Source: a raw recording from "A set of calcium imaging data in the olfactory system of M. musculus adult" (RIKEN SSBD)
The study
In vivo two-photon GCaMP imaging of sensory neurons, their axon terminals in olfactory bulb glomeruli, and mitral/tufted cells, comparing activity during nasal airflow (natural breathing, artificial sniffing or continuous flow) and during odors at several dilutions.

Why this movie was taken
It is one recording of many, here mitral/tufted cells (dendrites in glomeruli, inferred) in a living mouse given valeraldehyde 1:1000 with periodic airflow, one artificial sniff per 0.6 s (odor and airflow inferred from labels and the series' signals); a matching recording uses continuous airflow. GCaMP (variant not recorded) brightens when calcium rises. Both panels show the same 509 x 24 µm strip, 0.66 µm per pixel. Top: fluorescence in gray, fixed contrast. Bottom: dF/F against the mean of 41-46 s: black no change, red +30%, yellow +80%, white +150% or more, blue -25%, cyan -50%. 188 frames, 0.106 s apart, each the mean of 3 scans, cover 41.0-60.8 s of a 315 s recording. Stimulus times were not recorded; the first of six odor presentations is inferred to start at about 48 s, and its end is not given. There is no motion or bleaching correction, so tissue shifts can also appear as red or blue; the detector offset is not subtracted. No structure is labelled.

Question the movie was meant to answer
Does calcium signal along the strip change during periodic airflow and around the inferred odor onset, and if so where, when and in which direction?

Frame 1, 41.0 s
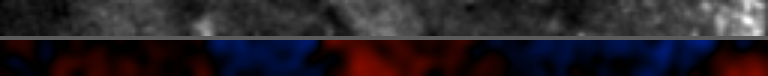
Mitral and tufted cells, the output neurons of the olfactory bulb, probably fill the several neighbouring glomeruli seen here with dendritic tufts, each mitral cell sending its primary dendrite into just one (PMC5189955). From other work, each glomerulus gathers axons from sensory neurons carrying one receptor type. These axons release glutamate onto the tufts, while periglomerular and other local interneurons inhibit both sides, so a tuft's calcium can rise or fall. Sensory neurons also respond to air pressure itself (PMC8007577), so each artificial sniff, every 0.6 s, may drive the glomeruli without odor. The recording asks how that rhythm shapes activity before and after valeraldehyde, expected near 48 s.

At this moment, before the inferred odor, the tufts are not uniformly at rest. GCaMP fluorescence forms patches tens of micrometres wide, consistent with glomerular neuropil separated by dimmer tissue, and is brightest at one end, where expression, resting calcium or focus may differ. Against the 41-46 s mean, a mid-strip patch is modestly raised, by about 10-15%, while domains on either side are near or slightly below it. Neighbouring glomeruli may therefore be at different phases of airflow-driven or spontaneous activity. One frame cannot establish a rhythm.

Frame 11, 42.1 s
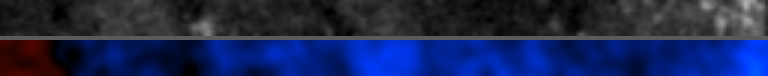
The tufts are now cycling largely together before the inferred odor. Along most of the strip, GCaMP fluorescence rises by up to about 20% near 41.2 s, falls below the mean by 41.5 s, rises again at 41.7-41.8 s and is low again now, deepest at about -20% in the mid-strip patch and at the bright end. Two swings about half a second apart fit one per 0.6 s sniff, so airflow is probably driving sensory input, with inhibition helping to end each pulse.

The glomerular patches are not fully in step. The mid-strip patch was already up at 41.0 s and below the mean by 41.3 s, when a broad patch toward the dim end was still high, supporting the phase differences suggested earlier. That patch barely joins the second swing. The dim end runs nearly opposite at much smaller size, which could reflect inhibition or a different input phase.

Because the landmarks stay in place, sideways drift is unlikely to explain this. Focus shifts locked to the airflow are not excluded by two cycles alone.

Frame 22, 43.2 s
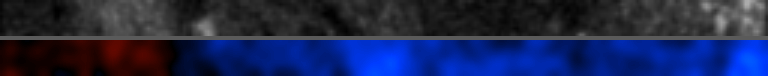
The tufts keep following a rhythm close to the sniff cycle, with no odor yet expected. Most of the strip is low at 42.1 s, 10-20% above the mean at 42.3 s, low at 42.7 s, high at 42.9-43.0 s and low again now. Troughs roughly 0.5-0.6 s apart strengthen the case that each airflow pulse drives sensory input, and the matching continuous-airflow recording shows no such rhythm before odor, so the pulses themselves are needed.

Timing again differs between glomerular patches. The mid-strip patch is already up at 42.8 s, while the broad patch toward the dim end is still below its mean; that patch is still raised now, after mid-strip has fallen. It therefore joins this cycle late, possibly because its sensory input arrives later or local inhibition delays it. The dim end's weak opposite swings could also be a phase difference rather than inhibition.

The fall since 43.0 s takes 0.2-0.3 s. The variant is not recorded, but GCaMP6f can decay in about 150 ms (PMC7378796), so falling calcium could account for it without tissue movement.

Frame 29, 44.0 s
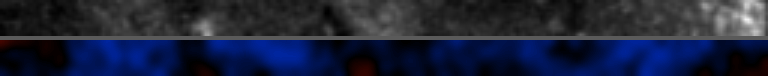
The tufts go through another sniff-length cycle, still before the expected odor, and the order of recruitment now repeats. From a shared low at 43.2-43.3 s, GCaMP fluorescence rises above the mean at 43.4 s, most strongly in the mid-strip patch and at the bright end, while the domain just short of that end is still low. By 43.5 s that domain and the patch on the dim side of mid-strip have joined. All are low again by 43.8 s, and the mid-strip and bright end are deepest at 43.9 s but first back near the mean at 44.0 s. The same regions leading twice suggests that their glomeruli receive earlier or stronger airflow-driven input, with later ones probably delayed by weaker drive or local inhibition.

The broad patch toward the dim end shows no clear peak here, so its response may vary between sniffs. The extreme dim end again swings weakly opposite, which inhibition, lag or rhythmic tissue movement could explain.

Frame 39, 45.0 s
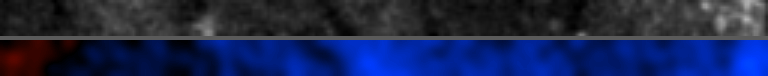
The tufts complete two more sniff-length cycles before the expected odor, each up to about 15% above the mean. GCaMP fluorescence rises along most of the strip by 44.2 s, is low at 44.5 s, high at 44.7-44.8 s and low now, near -20% at mid-strip and the bright end. Since 41.2 s, six cycles average about 0.6 s, as expected if airflow paces sensory input.

The broad patch toward the dim end lags in both: it peaks at 44.3 s, when mid-strip and the bright end have already dropped, and reaches its high only at 44.8 s. It therefore does follow the rhythm, probably through later input or local inhibition.

The dim end again runs nearly opposite, raised by less than 10% at 44.5 s and now. A lead, a lag or inhibition could explain this. The fall after 44.8 s takes about 0.2 s, within reach of a fast GCaMP. The bright end's structures brighten and dim by different amounts in place, as expected if some cells follow the sniffs more strongly than others. Small focus shifts tied to airflow remain possible, but are not needed for the swing.

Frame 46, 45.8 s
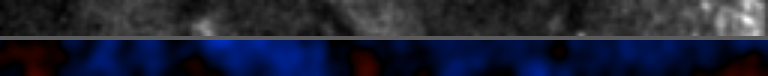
The tufts complete another sniff-length cycle before the expected odor, and one region now behaves like a single glomerulus with its own timing. From the low at 45.0 s, the mid-strip patch and the bright end again recover first and lead the rise at 45.2 s. The domain just short of the bright end is then still near its mean, but at 45.4 s it is the most strongly raised part of the strip, at just over 20%, and it stays slightly raised at 45.6 s when both neighbours have fallen below their means.

This domain is about 70 µm wide, a plausible glomerular size, and its edges are sharp. A smooth tilt of the tissue would not easily produce that, so its tufts probably receive later sensory input or are held back by local inhibition. Most of the strip is deeply low by 45.7 s, and the dim end again runs nearly opposite. Mid-strip and the bright end are already recovering now, as the next cycle begins.

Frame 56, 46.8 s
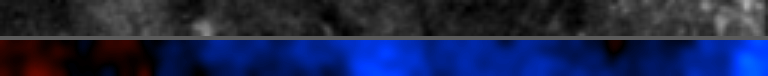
The tufts go through two more sniff-length cycles before the expected odor, and the same glomerular patches lag in both. GCaMP fluorescence is up along most of the strip at 46.0 s, low at 46.3 s, up again at 46.5-46.6 s and low now. At 46.1 s, mid-strip and the bright end are already back near their means, while the domain just short of the bright end and the broad patch toward the dim end remain 12-14% raised. At 46.5 s, the broad patch is still near its mean, and both late patches are higher at 46.6 s.

These late patches lie on opposite sides of mid-strip, so a simple tilt fits poorly; different input timing or local inhibition is more likely. The current trough, a little short of -25% at mid-strip and the bright end, need not mean inhibition below rest, because the reference averages peaks and troughs. The dim end's repeated opposite swing is confined to its own patch, which favors a glomerulus with a different sniff phase.

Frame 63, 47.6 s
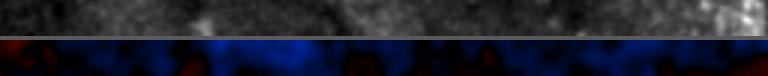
The tufts complete one more sniff-length cycle before the expected odor, in the same order of recruitment. From the low at 46.8-46.9 s, GCaMP fluorescence at mid-strip and the bright end jumps about 15% above the mean by 47.0 s. The patches toward the dim end join fully at 47.1 s, while the domain just short of the bright end is still only near its mean. By 47.5 s, mid-strip and the bright end are deepest, and both are back near the mean now.

This cycle falls after the 41-46 s reference window yet swings by a similar amount, so baseline airflow drive is probably stable, a useful comparison for the odor.

A compact bright spot, about 10-15 µm wide and perhaps a juxtaglomerular cell body, swings with the neighbouring neuropil but only about half as much, from roughly +8% to -8%. Weak calcium swings of its own, or light from surrounding tufts, could explain this; either way, the rhythm is stronger in the tufts.

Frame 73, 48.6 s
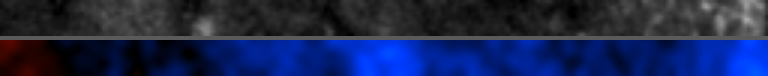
The tufts complete two more sniff-length cycles, with no clear odor response yet around the inferred onset. By 47.8 s GCaMP fluorescence is above its mean along most of the strip. The broad patch toward the dim end, about 70-80 µm wide, reaches about 23% by 47.9 s, while mid-strip and the bright end have already fallen just below their means. It is near its mean at 48.1 s and rises only weakly, and late, at 48.4-48.5 s.

This patch rose by about as much at 41.2 s, well before odor, so the stronger pulse lies within its sniff-to-sniff variability and need not be first contact with valeraldehyde. The patch's sharp edges favor variation in its own input or inhibition over smooth tissue tilt.

Elsewhere the rhythm is unchanged, with mid-strip and the bright end again deepest now, near -24%, and the dim end in its usual small opposite swing. The output of these glomeruli thus still appears paced by airflow alone.

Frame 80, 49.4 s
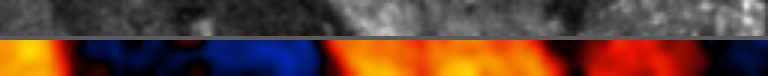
The tufts now show a clear, glomerulus-selective response, probably to valeraldehyde reaching their sensory neurons a little over a second after the inferred onset. One ordinary sniff cycle comes first, peaking at 48.8-49.0 s with modest rises. Then the dim end jumps to more than 60% above its mean at 49.3 s. Mid-strip and its neighbor toward the bright end follow about 0.1 s later, reaching about 55% at 49.4 s, and the domain just short of the bright end is at about 25% and rising.

The broad patch beside the dim end stays near its mean, its other neighbor falls to about -12%, and the extreme bright end is still slightly low when it would normally be rising, so receptors there are probably weakly activated or their tufts inhibited.

Sharp borders and steady landmarks make tissue motion an unlikely main cause. The dim end's lead suggests that its earlier "opposite" swing may reflect early input. Whether the response is sustained remains open.

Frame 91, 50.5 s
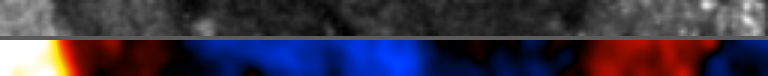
The odor response repeats on further sniffs, with each glomerulus keeping its own timing and trend. The dim-end tufts return to baseline at 49.8 s, peak near 140% at 50.0 s, fall to about 33% at 50.3 s and climb again to about 150% now, while mid-strip and the bright end are at or just past their troughs. These separate, early peaks suggest strong input on each sniff to a sensitive glomerulus, so its pre-odor "opposite" swing was probably a phase lead rather than inhibition.

The domain just short of the bright end passes 100% at 49.6 s and again at 50.1-50.2 s. Mid-strip weakens, from about 70% to 40%, and is now about 20% below its mean, perhaps through adaptation or inhibition; its neighbor toward the bright end also drops back, from near 90% to about its mean.

The broad patch responds late, with 28% at 49.7 s and over 40% at 50.3 s. The extreme bright end stays below its mean, near -30% at 49.8 and 50.4 s, even beside an excited neighbor. The matching continuous-airflow recording shows the same suppression, so it is probably odor-evoked. Suppression of mitral and tufted cells can persist when presynaptic inhibition is blocked (PMC8578712), so lateral inhibition of the tufts is likely.

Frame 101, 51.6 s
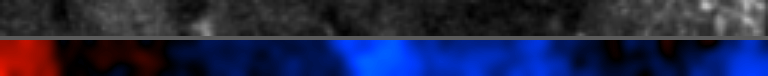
The odor response fades over this interval, while the airflow rhythm continues. The dim-end tufts fall from about 150% above their mean to about 75% at 50.8 s, hold there with a small further rise to about 80% at 51.0 s, then drop to about 20% by 51.4 s. That weak shoulder comes one sniff after the last large peak, so the later sniffs probably bring much less drive. Odor ending, receptor adaptation or feedback inhibition of sensory terminals could each explain this, with slow calcium clearance filling part of the tail.

The domain just short of the bright end now reaches only about 17% at 51.4 s. The extreme bright end regains peaks of 22-25% at 50.6 and 51.3 s, slightly above its pre-odor peaks, so its suppression has lifted, as expected if lateral inhibition wanes with its neighbor's excitation.

Mid-strip, excited at 49.4-50.1 s, now stays slightly below its mean even at sniff peaks and drops to about -30% at 51.1 s. Its neighbor toward the bright end, also excited before, now barely reaches 2% at its peak. Previously excited glomeruli are thus depressed, by lasting inhibition or weakened sensory input, while the unexcited neighbor toward the dim end still rises by about 18%, which argues against a shared focus shift.

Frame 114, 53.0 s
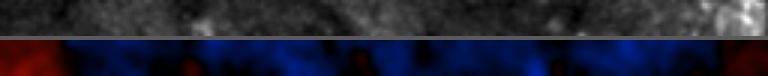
The tufts settle back toward their pre-odor rhythm, but the depression left by the odor response is lifting only slowly. GCaMP fluorescence peaks along much of the strip at about 52.0 and 52.5 s, with troughs near 52.2 and 52.9 s, as expected from continued airflow drive.

Mid-strip reaches just above its mean at 51.9 s and about 5% at 52.5 s, still far below its usual peaks, and its troughs at 52.2 and 52.9 s are equally deep, near -28%. Its recovery therefore shows first in the sniff-driven peaks, probably as inhibition wanes or sensory terminals recover from strong activation. Its neighbor toward the bright end recovers alongside, peaking at 5% and then 8%.

The familiar order also persists: the bright end is up at 51.8 s while the broad patch is still below its mean, and the domain just short of the bright end stays raised at 52.8 s.

The dim-end tufts remain about 5-20% above their mean, dipping at the other patches' peaks. Slow calcium clearance or residual odor input could hold the level up, with the glomerulus's own opposite-phase swing on top.

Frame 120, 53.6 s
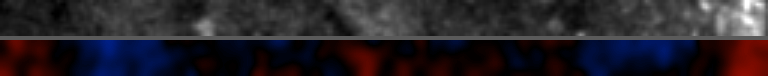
The tufts complete another sniff-length cycle in close to their pre-odor order, so the airflow drive again outweighs the odor's after-effects. GCaMP fluorescence jumps above the mean across most of the strip at 53.1 s, including mid-strip by about 8%, half its usual peak, and by 53.3 s mid-strip and the bright end have dropped. The patch on mid-strip's dim side and the domain just short of the bright end peak at 53.2 s, at 12-16%, and outlast them. Mid-strip and the bright end are also first to recover now, supporting waning inhibition or gradually restored sensory input at mid-strip.

The broad patch barely rises, consistent with its variable response before odor.

The dim-end tufts fall to about their mean by 53.2 s, then return to about 14% during the others' trough. Slow calcium clearance alone cannot explain that renewed rise, so the opposite-phase swing is now the main signal there. Offset sensory input or inhibition could produce it.

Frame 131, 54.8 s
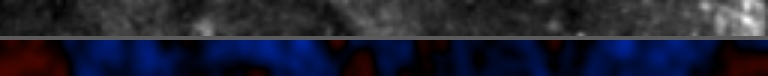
The tufts complete two more sniff-length cycles in their pre-odor order, so the odor's after-effects have largely passed and airflow again sets the pace. By 53.8 s, GCaMP fluorescence at mid-strip has already dropped to about its mean, while the domain just short of the bright end and the patch on mid-strip's dim side are up by about 13%. Mid-strip and the bright end are deepest at 54.0 s, near -25%, and first to recover at 54.1 s. Mid-strip then rises by about 10% with its neighbors at 54.2-54.4 s, further evidence that its input is recovering or its inhibition waning, although it was at 15-19% before the odor.

The broad patch reaches about 18% at 53.8 s but is only near its mean at 54.3 s. It thus still varies strongly from sniff to sniff, as it did before odor, which suggests unsteady sensory input or inhibition rather than a renewed odor response.

The dim end still swings nearly opposite the others, by roughly 10%, leaving offset input or inhibition as possible causes.

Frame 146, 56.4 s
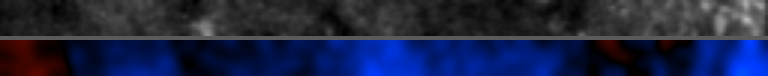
The tufts run three more sniff-length cycles with no renewed odor-like response, so airflow alone probably drives this interval. GCaMP fluorescence is above its mean along most of the strip at 55.0, 55.6 and 56.1 s and low at 55.3, 55.8 and now, close to one swing per sniff.

Mid-strip now takes almost a full part: at 56.1 s it rises by about 13% and the bright end by about 17%, after troughs near -25% at 55.8 s. Its post-odor depression has therefore largely gone. At 55.6 s both are already near their means while the broad patch and the domain just short of the bright end remain raised by about 10%, and that domain is again near its mean now as both fall. The late glomeruli have thus kept their delay.

The dim end still swings nearly opposite, up to about 12% at 55.3 s. The compact bright spot again brightens and dims in step with its neighbors but less strongly, as expected if it is weakly driven or collects some light from the surrounding tufts.

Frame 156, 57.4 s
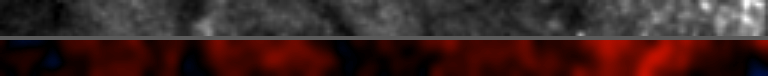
The tufts run one full sniff-length cycle and most of a second, again in their pre-odor order and with no odor-like response, so airflow probably still sets the pace. From the low at 56.4-56.5 s, GCaMP fluorescence at mid-strip and the bright end is first back slightly above the mean at 56.6 s. Most of the strip is raised at 56.7-56.8 s, by about 10-20%, then low by 57.0-57.1 s.

The second cycle separates early and late glomeruli clearly. Mid-strip, its neighbor toward the bright end and the bright end rise at 57.2 s, while the broad patch and the domain just short of the bright end are still below their means. Now that domain reaches about 16% and the broad patch has joined, but mid-strip is already near its mean. The delay thus survives the odor episode, favoring a stable difference in input timing or local inhibition.

The dim end still swings nearly opposite, highest at about 10% at 57.1 s, close to its pre-odor size. This too looks like a stable phase difference for that glomerulus, although its cause remains unresolved.

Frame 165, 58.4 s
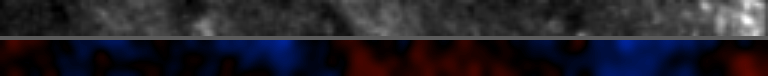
The tufts complete one more full sniff-length cycle and begin another with no odor-like response, so airflow probably still sets the pace. GCaMP fluorescence is low along almost the whole strip at 57.6-57.7 s, about 15% above its mean across most glomerular patches by 57.9-58.0 s, and low again over much of it by 58.2-58.3 s.

The late glomeruli are late to fall as well as to rise. Mid-strip and the bright end are already below their means at 57.5 s while the broad patch and the domain just short of the bright end remain slightly raised, and at 58.1 s the same pairs separate again, with the late pair still about 10% up. Now the early pair has just risen above its mean from a trough near -25%, while the late pair is low. A shift of the whole cycle fits later sensory input better than inhibition that merely blunts the onset, although inhibition could also end the early pulses sooner.

The dim end again swings nearly opposite, raised by just under 10% at 57.7 s and near its mean at 57.9-58.0 s.

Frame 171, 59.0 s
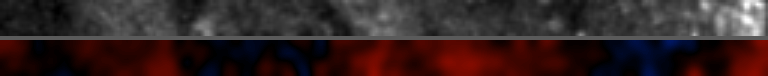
The tufts run another sniff-length cycle, but this time the broad patch toward the dim end does not fall with its neighbors. GCaMP fluorescence rises by roughly 10-20% across most of the strip at 58.5-58.6 s. Mid-strip and the bright end then drop below their means by 58.7 s, to about -25% at 58.8 s, and are back above them now.

The broad patch instead stays raised throughout, by a modest 5-11%, while the tufts beside it toward mid-strip fall to about -10%. Local excitation, prolonged sensory input or weaker inhibition on this sniff could hold it up. So sharp a border fits a glomerulus-specific change better than a shared focus shift. Its amplitude is within its usual range, so it need not be a new odor response.

The domain just short of the bright end again rises late, still slightly low now, but falls almost with the others, so its fall is not always delayed. The dim end still swings nearly opposite, slightly low at 58.6 s and raised at 58.8 s.

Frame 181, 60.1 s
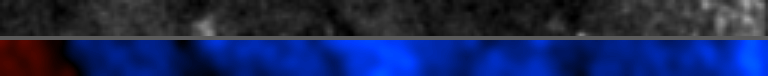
The tufts complete two more sniff-length pulses, and the broad patch's unusual hold ends, with no odor-like response. GCaMP fluorescence in the patch is still raised at 59.2 s, near its mean at 59.3 s and about 8% below it at 59.4-59.5 s. It then rises only weakly, to about 4% at 59.9 s. The hold therefore bridged one trough, as expected from sniff-to-sniff variation in sensory input or inhibition rather than a lasting change.

The domain just short of the bright end outlasts the early glomeruli twice, still above its mean at 59.3 and 59.9 s when mid-strip and the bright end are already below theirs. Its near-simultaneous fall at 58.7-58.8 s was thus the exception, and later input remains the simplest reading.

Mid-strip's neighbor toward the bright end reaches about 20% and the one toward the dim end about 15% at 59.8 s. Now almost every tuft is low, mid-strip and the bright end near -24%, and the compact bright spot also dips by about 9%, while the dim end is again raised. So shared a trough, recurring once per sniff, fits airflow pacing, with the dim end at its own phase.

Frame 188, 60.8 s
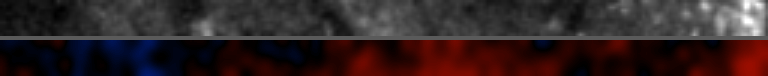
The tufts run one more complete sniff-length pulse and start another in the familiar order, so airflow probably still paces them about 11 s after the odor response began. GCaMP fluorescence at mid-strip, its neighbor toward the bright end and the bright end recovers first at 60.2 s, while the domain just short of the bright end is still low. Most tufts are raised at 60.3 s, that neighbor by about 20%. By 60.5 s mid-strip and the bright end have fallen to about -10%, but the late domain is still up by about 9% (locally over 20%), again favoring later input. Almost all are low at 60.6-60.7 s, and the early regions lead again now.

The broad patch rises by about 8% at 60.4 s, another weak sniff. The dim end stays nearly opposite.

Overall, the odor added a transient, glomerulus-selective response to a stable rhythm. The bright end takes about 0.3 s to fall from +15% to -26%. Some odor-driven patches lost calcium signal as quickly, so the rhythm's falls are compatible with calcium clearance, and its absence under continuous airflow points to sniff-driven input. Small focus changes locked to the airflow could still add to it.

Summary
Mitral and tufted cell tufts probably receive glutamate from sensory neurons in each glomerulus, while local interneurons restrain both. From 41 to 49.2 s, most tufts swing once per 0.60 s, usually 10-20% above and 10-25% below their mean, as expected if each artificial sniff drives sensory input. Mid-strip and the bright end lead; the domain just short of the bright end follows by about 0.07 s and the broad patch, which varies from sniff to sniff, by about 0.1 s. The dim end swings weakly and nearly opposite, about 0.25 s ahead.

From 49.3 s, probably as valeraldehyde arrives, glomeruli diverge. The dim end peaks on three sniffs, at about 65, 140 and 150% (49.4, 50.0 and 50.5 s). Mid-strip, its neighbor toward the bright end and the late domain peak on two, the late domain passing 100% at 49.6 s and again at 50.1-50.2 s; mid-strip and that neighbor are then depressed. The broad patch rises by over 40% at 50.3 s. The bright end is suppressed to about -30%. The response fades by about 51.4 s, mid-strip's peaks recover gradually until about 55 s, and the earlier rhythm continues to 60.8 s.

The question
Yes, with limits. Calcium signal changes from 49.3 s, in different directions by glomerulus: up at the dim end, late domain, mid-strip, its neighbor toward the bright end and the broad patch (49.3-50.5 s); down at the bright end (49.8, 50.4 s); later down at mid-strip and that neighbor (51.1, 51.6 s). This is clear, although linking it to valeraldehyde rests on inferred timing. A sniff-length rhythm is also clear before and after. In the matching continuous-airflow recording the rhythm is essentially absent while a similar odor response remains, so periodic airflow causes the rhythm. Timing is even within a glomerulus and steps at its borders, sideways movement is about half a micrometre or less, and its falls are no faster than those after odor, so it is probably mostly calcium. Motion is uncorrected and no airflow trace exists, so a small focus contribution remains possible. Because the detector offset is not subtracted, true fractional changes may be larger.

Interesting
1. The late domain lags mid-strip by about 0.07-0.08 s both before and after odor (45.4, 57.4, 60.5 s). This could mean glomerulus-specific input timing or delayed inhibition. Fairly sure of the lag, unsure of the cause. Test: record airflow, image sensory terminals in the same glomeruli, and block local inhibition.

2. The dim end swings nearly opposite the others during airflow, yet responds most strongly to odor and about 0.1 s ahead of them (49.3, 50.0 s). Its odor peaks may keep the glomerulus's own early sniff phase. Moderate confidence, because its swing is small and only a few odor sniffs are seen. Test: motion-correct with a calcium-insensitive marker, shift sniff timing and repeat odors.

3. Mid-strip and its neighbor toward the bright end go from excitation (49.5 s) to depression that takes several seconds to lift, while the bright end is suppressed beside an excited domain. Both effects also occur under continuous airflow, so neither needs sniffing. Lateral inhibition, presynaptic inhibition or sensory adaptation could contribute; in other work, suppression of mitral and tufted cells persisted when presynaptic inhibition was blocked (PMC8578712). Sure of the changes, unsure of the cause. Test: compare terminal and tuft signals across six presentations, with GABA receptors blocked.

